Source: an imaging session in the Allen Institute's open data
# An echo in the inhibitory cells of visual cortex

A striped pattern appears for a quarter of a second and disappears. The screen has done two things, but one group of inhibitory neurons in this mouse's primary visual cortex answers three times. The cells respond when the pattern comes, again when it goes, and once more about 215 ms later, while the screen is plain grey. In a mouse sitting still, this echo is at least as large as the response to the pattern's arrival. It shrinks when the mouse licks or runs, and probably when the pattern is different from the last one.

The echo belongs to an ordered sequence of inhibition that repeats with every flash. This session shows that sequence in an animal early in training, which licked impulsively for half an hour, performed well for fifteen minutes, and then gave up the task and ran on and off.

## The circuit and the experiment

Inhibitory neurons are a minority in cortex, but they govern when the excitatory majority can fire. Other work has established a division of labour among them. Parvalbumin (PV) cells follow their input quickly and inhibit cell bodies. Somatostatin (SST) cells are recruited more slowly and inhibit dendrites. VIP cells mainly inhibit SST cells and are strongly driven by movement and arousal.

This mouse, a male of six and a half months, carried the fast calcium indicator jGCaMP8s in inhibitory cells of all kinds. The different kinds can therefore be compared at the same moment, but none can be identified with certainty. The account covers 326 cells in three of eight imaged planes, at depths of 115, 154 and 193 µm in upper layer 2/3, across a field 400 µm wide. Activity is given as the percentage change in fluorescence (ΔF/F).

The mouse was at the stage of training where gratings are flashed with gaps between them, so that each must be compared with one no longer visible. A grating appeared for 250 ms every 750 ms. Now and then it turned by 90°, and a prompt lick earned water. Licking too early postponed the change. The hour held 4,798 flashes and 199 changes. Stillness here means a quiet wheel and no licks; pupil, posture and brain motion are unknown.

Each cell was sampled 9.5 times a second. Because the samples fell at different moments on different flashes, the average response can be followed much more finely. The first responses appear implausibly soon after the logged onset, so times counted from onset are probably short by a few tens of milliseconds. Intervals between peaks are unaffected.

## 1. Inhibitory cells take turns within each flash

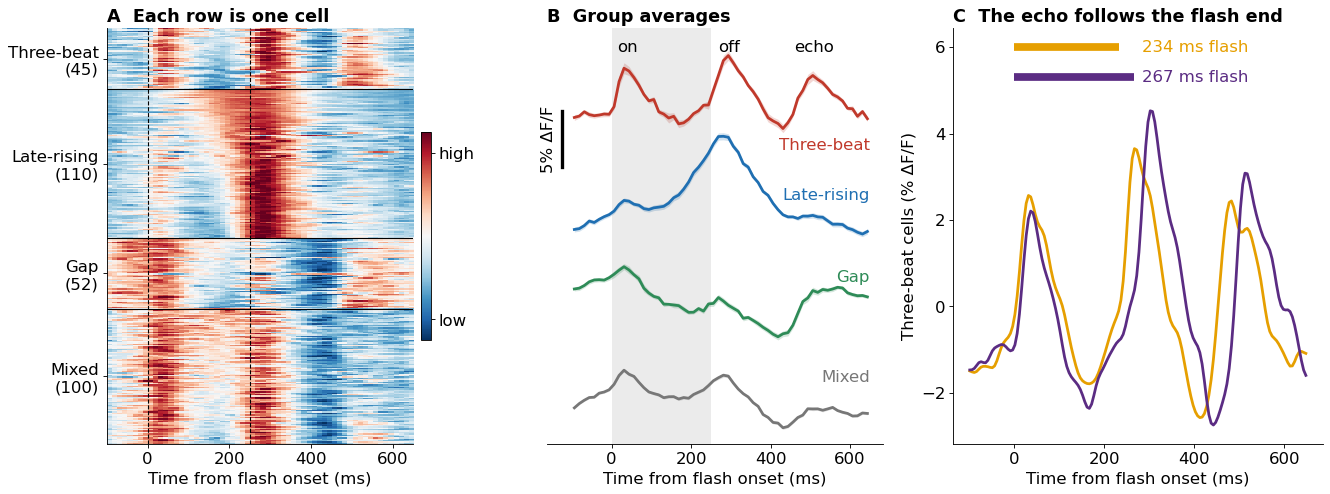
Almost every cell followed the flashes, and 307 had a time course that repeated in separate halves of the data. These fall into four loose groups (panels A and B above). The boundaries are soft, but 90% of the cells landed in the same group in both halves.

The 45 **three-beat cells** peaked at about 40, 285 and 500 ms after onset. The 110 **late-rising cells** responded weakly at first, climbed during the flash and peaked just after it ended. The 52 **gap cells** declined during the flash and recovered in the grey interval. The other 100, the **mixed cells**, had small onset and offset peaks and resembled the surrounding mesh of inhibitory fibres, which probably supplies part of their signal. All but the late-rising group sank into a shared trough near 425 ms.

Activity rose in 40% of cells as the grating appeared and in 41% as it disappeared. Removing the whole signal of the surrounding fibres, a deliberately harsh correction, left 20% and 29%. More than half of those rising at offset, chiefly late-rising cells, were already climbing beforehand. An abrupt response to the disappearance was largely confined to the three-beat cells. These were scarce in the shallowest plane, making up 5% of cells at 115 µm against 20% and 18% in the two deeper planes.

The likely cause of the sequence is that different cell types receive different synapses. Brisk responses suit PV cells. A slow climb suits SST cells, whose excitatory inputs strengthen during a burst and whose visual responses are known to be delayed (Ma et al., 2010). Suppression by the stimulus and recovery between flashes is how VIP cells behave with familiar images in this task (Garrett et al., 2020). These matches are guesses from timing.

## 2. The echo is timed from the end of the flash

Three evenly spaced peaks could be a single oscillation set off by the grating's arrival. An accident of the display tests this. Some flashes lasted 234 ms and others 267 ms, with about 760 of each available for comparison (panel C above).

Lengthening the flash by 33 ms moved the onset response by only 5 ms. It delayed the second peak by 31 ms (95% interval 18 to 39) and the third by 38 ms (32 to 44). The second peak is therefore a true offset response, and the third is timed from the offset too. Their spacing of about 215 ms corresponds to one cycle at 4.7 Hz. There was just time for another cycle before the next flash, but no comparable peak came.

In three-beat cells of the still mouse, the onset response measured 2.9% ΔF/F, the offset response 5.0% and the echo, relative to the dips on either side, 4.5%. These cells were picked for their shape, but the echo also appeared throughout the surrounding inhibitory fibres, which involve no such selection. Sixty cells showed both a significant rise into the echo and a significant fall after it, and 37 still did under the harsh correction. Stray screen light cannot explain it, since nothing on the screen changes at that moment.

Mouse visual cortex is known to produce 3 to 5 Hz oscillations after visual stimuli, and these reduce its responsiveness (Einstein et al., 2017). Such rhythms have been tied to the loop between thalamus and cortex (Nestvogel and McCormick, 2022). The echo may be a single cycle of this rhythm: the offset volley silences the loop, the loop rebounds, and the fastest inhibitory cells report the rebound. A rebound generated within cortex, or inherited from the retina, remains possible.

## 3. Movement weakens the echo, and change probably does too

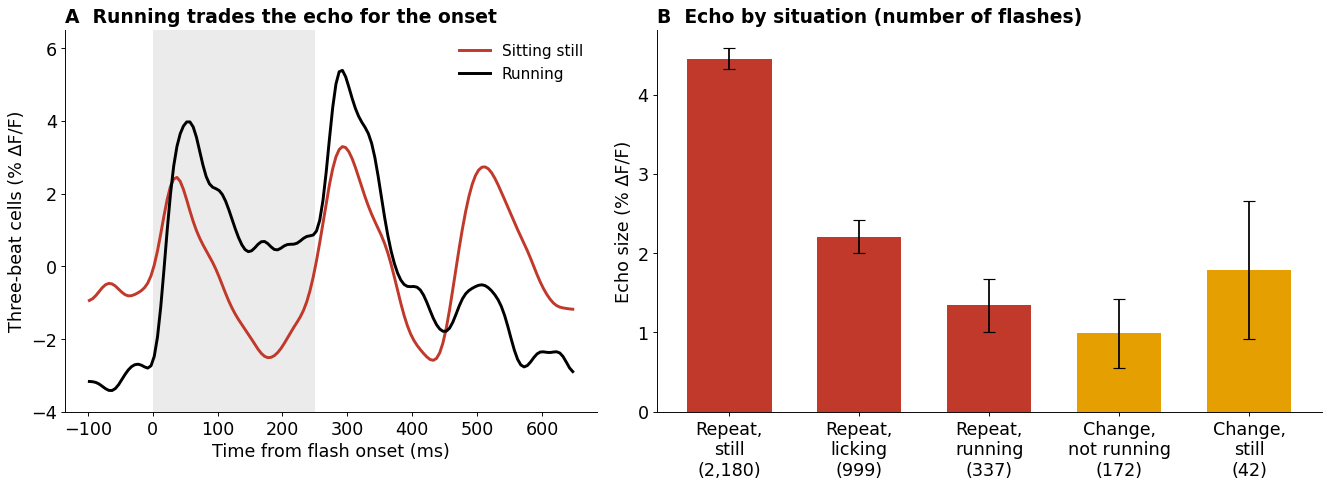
The three beats are regulated separately. During running, the onset response of three-beat cells was 6.6%, against 2.9% at rest, although the resting response also grew over the hour, to 3.8% in the last quarter. Their offset step hardly changed (5.0% and 4.8%), while the echo fell by 70%, from 4.5% to 1.4%. The surrounding fibres lost 85% of their echo. Licking without running halved the echo in the cells, to 2.2%.

Elapsed time does not explain the loss, although most running came late. A short run at minute 25 also reduced the echo, to 1.6%, and when the mouse sat still near the end of the hour the echo was back at 3.9%.

A change of orientation cut the echo at its usual time to 1.0%. Part of this was a shift: after rewarded changes a peak of about 3% came some 60 ms early. Licking also contributes. However, on the 42 changes with no lick and almost no wheel movement, the echo was still only 1.8 ± 0.9%, against 4.3 ± 0.2% on equally quiet repeats (± standard error). That sample is small, and a brief arousal without movement could account for it.

Two results limit what the echo can mean. It was no clear sign of inattention, being similar just before detected changes (4.8 ± 0.4%) and missed ones (5.8 ± 0.7%). It was also not acquired during this hour, since it measured 4.6% in the first ten minutes.

Other work shows that familiar gratings come to evoke oscillations near 5 Hz (Kissinger et al., 2018), so earlier training days may have built the echo. A plausible mechanism for its loss is that arousal depolarises thalamic cells and prevents their rebound. The circuit would then follow the screen closely when the animal acts, and add a beat of its own when the animal waits.

## 4. Late-rising cells carry orientation best, and the old grating lingers

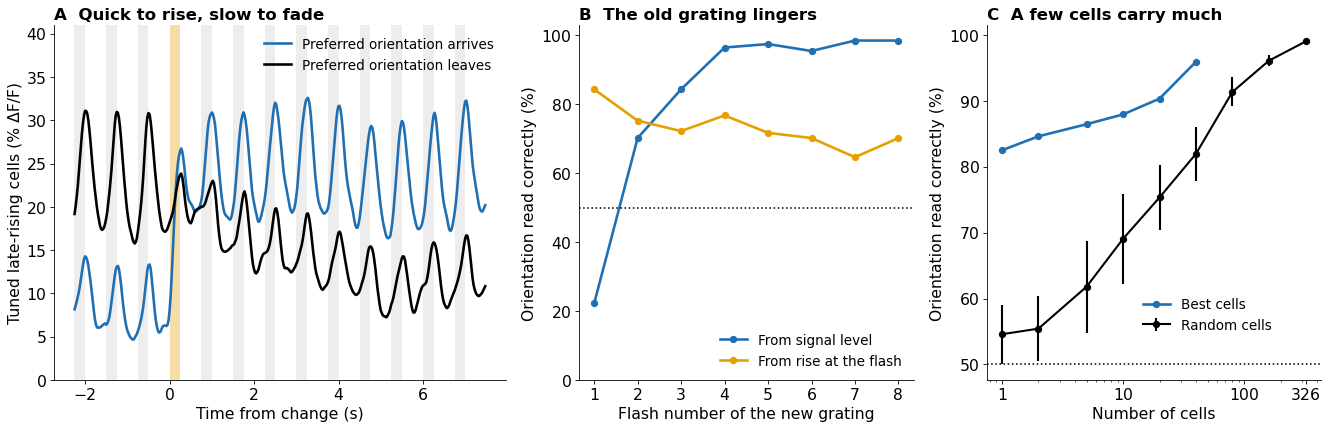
Orientation mattered to 93 cells (29%), after allowing for running, licking and time in the session. Tuning was concentrated in the late-rising group, where 51% of cells were selective, against 29% of three-beat cells, 21% of gap cells and 12% of mixed cells. Nineteen of the twenty most selective cells were late-rising. Their preferences were lopsided, even under the harsh correction: 49 of the 56 tuned late-rising cells favoured the orientation labelled 0°. About four in five tuned gap and three-beat cells favoured the other, so the population as a whole was far less biased.

Once a grating had repeated a few times, the cells identified its orientation from a single flash with 99% accuracy, in stretches of the session not used to train the readout. Without the late-rising group they still reached 94%. Ten random cells gave 69%, and about 80 were needed to pass 90%. The best single cell gave 82% (panel C). The population also separated gratings labelled 180° apart, with 90% accuracy for one pair and 98% for the other. These share an orientation and presumably differ in where the stripes fall, so inhibition here retains more detail than orientation alone.

On the first flash after a change, the same orientation readout was right only 22% of the time. It was still reporting the previous grating. It reached 70% on the second flash and 96% on the fourth (panel B), and it lagged whether or not the mouse licked.

The cells do not need several flashes to learn the new pattern. The rise in activity on that first flash already gave the new orientation 84% of the time. In 27 tuned late-rising cells, the first preferred flash evoked a larger rise than later ones, 19% ΔF/F against about 12%. The lag comes from a raised level between flashes. That level is established by one preferred flash and takes about three seconds to fall halfway once the preferred grating has gone (panel A).

A lingering trace of the last grating is just what this task requires. The simplest explanation, though, is slow clearance of calcium from the cells, and imaging cannot separate that from continued firing. If it is firing, these cells could keep the circuits for the old orientation inhibited while a new one passes.

## 5. The change signal holds while behaviour swings

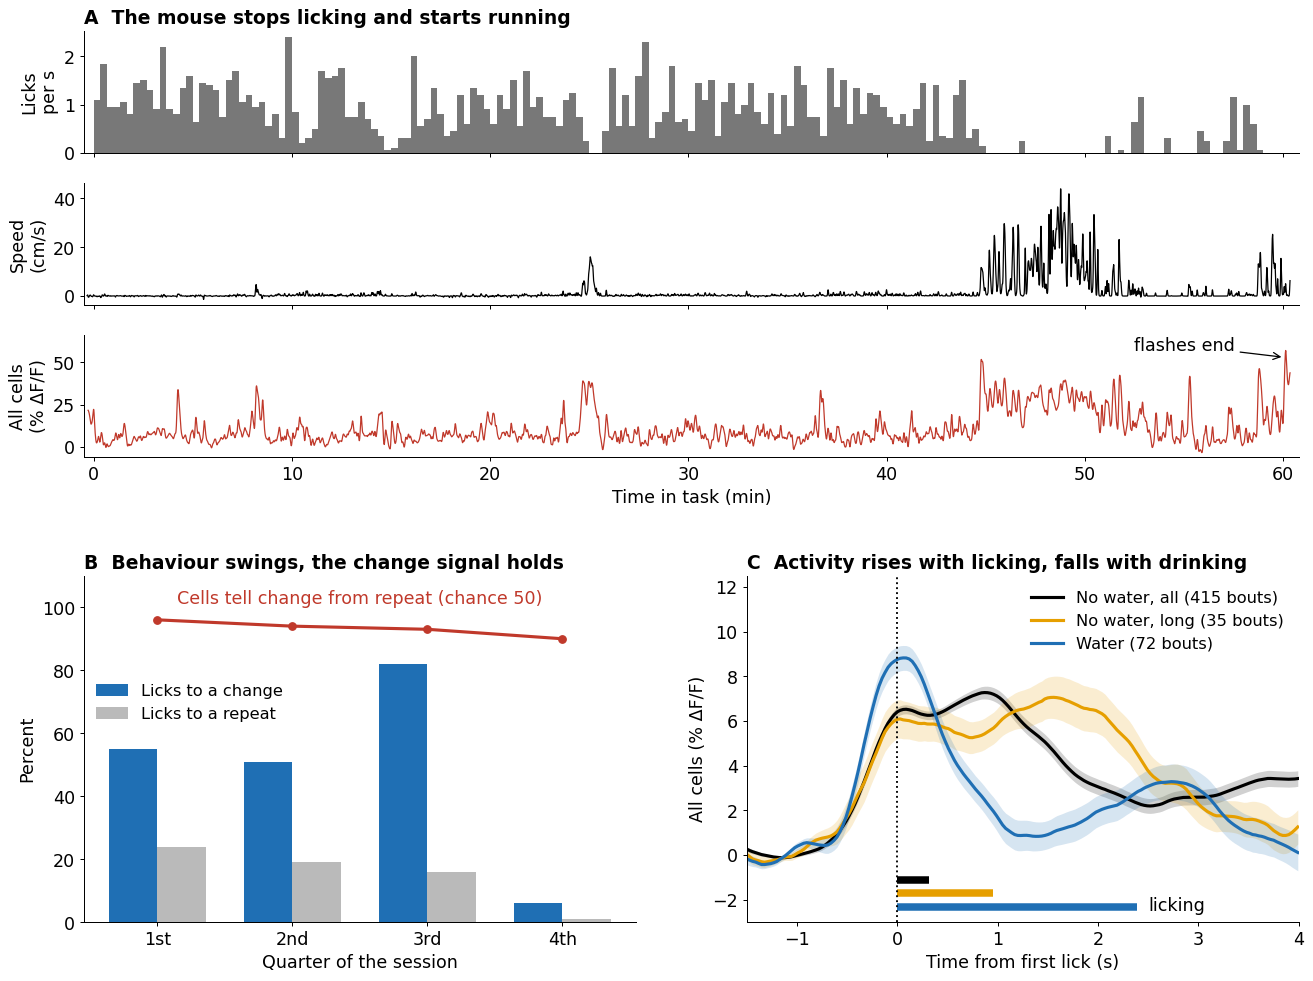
For 45 minutes the mouse licked in bouts about every four to five seconds, mostly without reward. It nevertheless used the screen. In the first two quarters of the session it answered 55% and 51% of changes, against 24% and 19% of repeats that came after a similar wait. In the third quarter it answered 82% of changes and 16% of repeats. Then, after receiving about 0.7 ml of water, it nearly stopped, answering only 6% of changes in the last quarter (panels A and B).

The inhibitory cells registered changes throughout. Given one change and one repeat, the population response picked out the change 96%, 94%, 93% and 90% of the time in the four quarters. This signal was spread thinly: ten random cells scored 67%, and 80 scored 83%.

It was not simply preparation to lick. The cells scored 92% when detected changes were set against repeats that also drew a lick, and 90% when the mouse stayed motionless. While the mouse was working, missed changes stood out from repeats as clearly as detected ones did (95% and 94%).

The overall size of the response did depend on movement. A change evoked a larger rise than the preceding repeats in 126 cells and a smaller one in only nine. But the average excess was about 4% ΔF/F during running and only 0.7 ± 0.5% when the mouse stayed still. In the still mouse, the signal lay mainly in which cells responded.

The probable mechanism is adaptation. Repetition weakens the pathways for one orientation and a new orientation arrives through fresh ones, with arousal amplifying the difference. The mouse's improvement in the third quarter came with no improvement in this already strong signal. Its performance was probably limited by how it used the evidence, and by its willingness to wait.

## 6. Activity rises with a lick bout and falls during drinking

Unrewarded bouts of licking came with a wave of activity in 289 of the 326 cells, averaging 6% ΔF/F, as large as a typical flash response. Only seven cells decreased. Under the harsh correction, 224 still increased. The wave was half grown 0.3 s before the tongue touched the spout, at nearly the time the wheel began to shift. Some two dozen small wheel movements without any lick brought a wave of about 8%, so it probably reflects movement or arousal in general.

Water did not prolong the wave (panel C). About one to two seconds after the first lick, activity was roughly 1% above baseline when the mouse was drinking and 5 to 6% when it had received nothing. In that interval 131 cells were less active with water and nine were more active, even though the drinking mouse moved the wheel more.

The late hump after a dry lick resembles a signal of disappointment, but its timing argues for something plainer. A second peak came 0.3 to 0.6 s after the last lick in short and long bouts alike. It also followed rewarded bouts, at a lower level, and these lasted 2.4 s against 0.3 s for dry ones. It may reflect a shift of posture as licking stops. Activity stayed high throughout dry bouts lasting a second, so the early fall seems to belong to drinking.

Reward activates most VIP cells across cortex during early learning of an auditory task (Szadai et al., 2022). No broad, sustained reward response appeared in this mixed population, although a brief one could be hidden in the first wave.

## 7. Running and the end of the flashes bring the largest activity

Running increased activity in 275 cells and reduced it in 13. The median increase was 18% ΔF/F, several times the average response to a flash. Gap and mixed cells rose most, by 28% and 30%. Three-beat cells rose by 15%, and late-rising cells by only 7%. Ten random cells were enough to tell running from stillness with about 96% accuracy.

The cells recruited by the long late run were the same ones recruited at minute 25 (correlation 0.92), which argues against drift. Orientation remained 99% readable during running. The most orientation-selective group is thus the one least moved by locomotion.

When the flashes ended, the population began to climb about 0.3 s after the next grating was due, roughly a second before the wheel moved. Over 18 s of grey screen it averaged 44% ΔF/F, up from 16% just beforehand and level with the most active stretch of running. The mouse made two short runs, but activity held at 37% through seven motionless seconds. Gap and mixed cells again led.

This happened only once, and surprise or arousal may have contributed. The grey screen before the task gave only 18%, against 7% during the first flashes, an excess carried mainly by mixed cells and absent from gap cells. The surge fits the known rise of VIP activity when an expected image is omitted (Garrett et al., 2020), and the mutual antagonism proposed between VIP and SST cells (Millman et al., 2020). One reading is that the flash train holds part of the inhibitory population down, and that its end releases them.

## What this adds up to

In this one mouse, inhibition in upper visual cortex has several parts with different timing. Fast cells mark both edges of a flash and add an echo, strongest when the animal is still and the pattern repeats. Slower cells best carry the identity of the grating. Gap and mixed cells respond most to running and to the end of stimulation.

That the fast, slow and gap cells are PV, SST and VIP cells is a guess that molecular identification could test. The thalamic origin of the echo is another. Following the same cells from their first sight of a grating would show whether the echo is built in or learned.

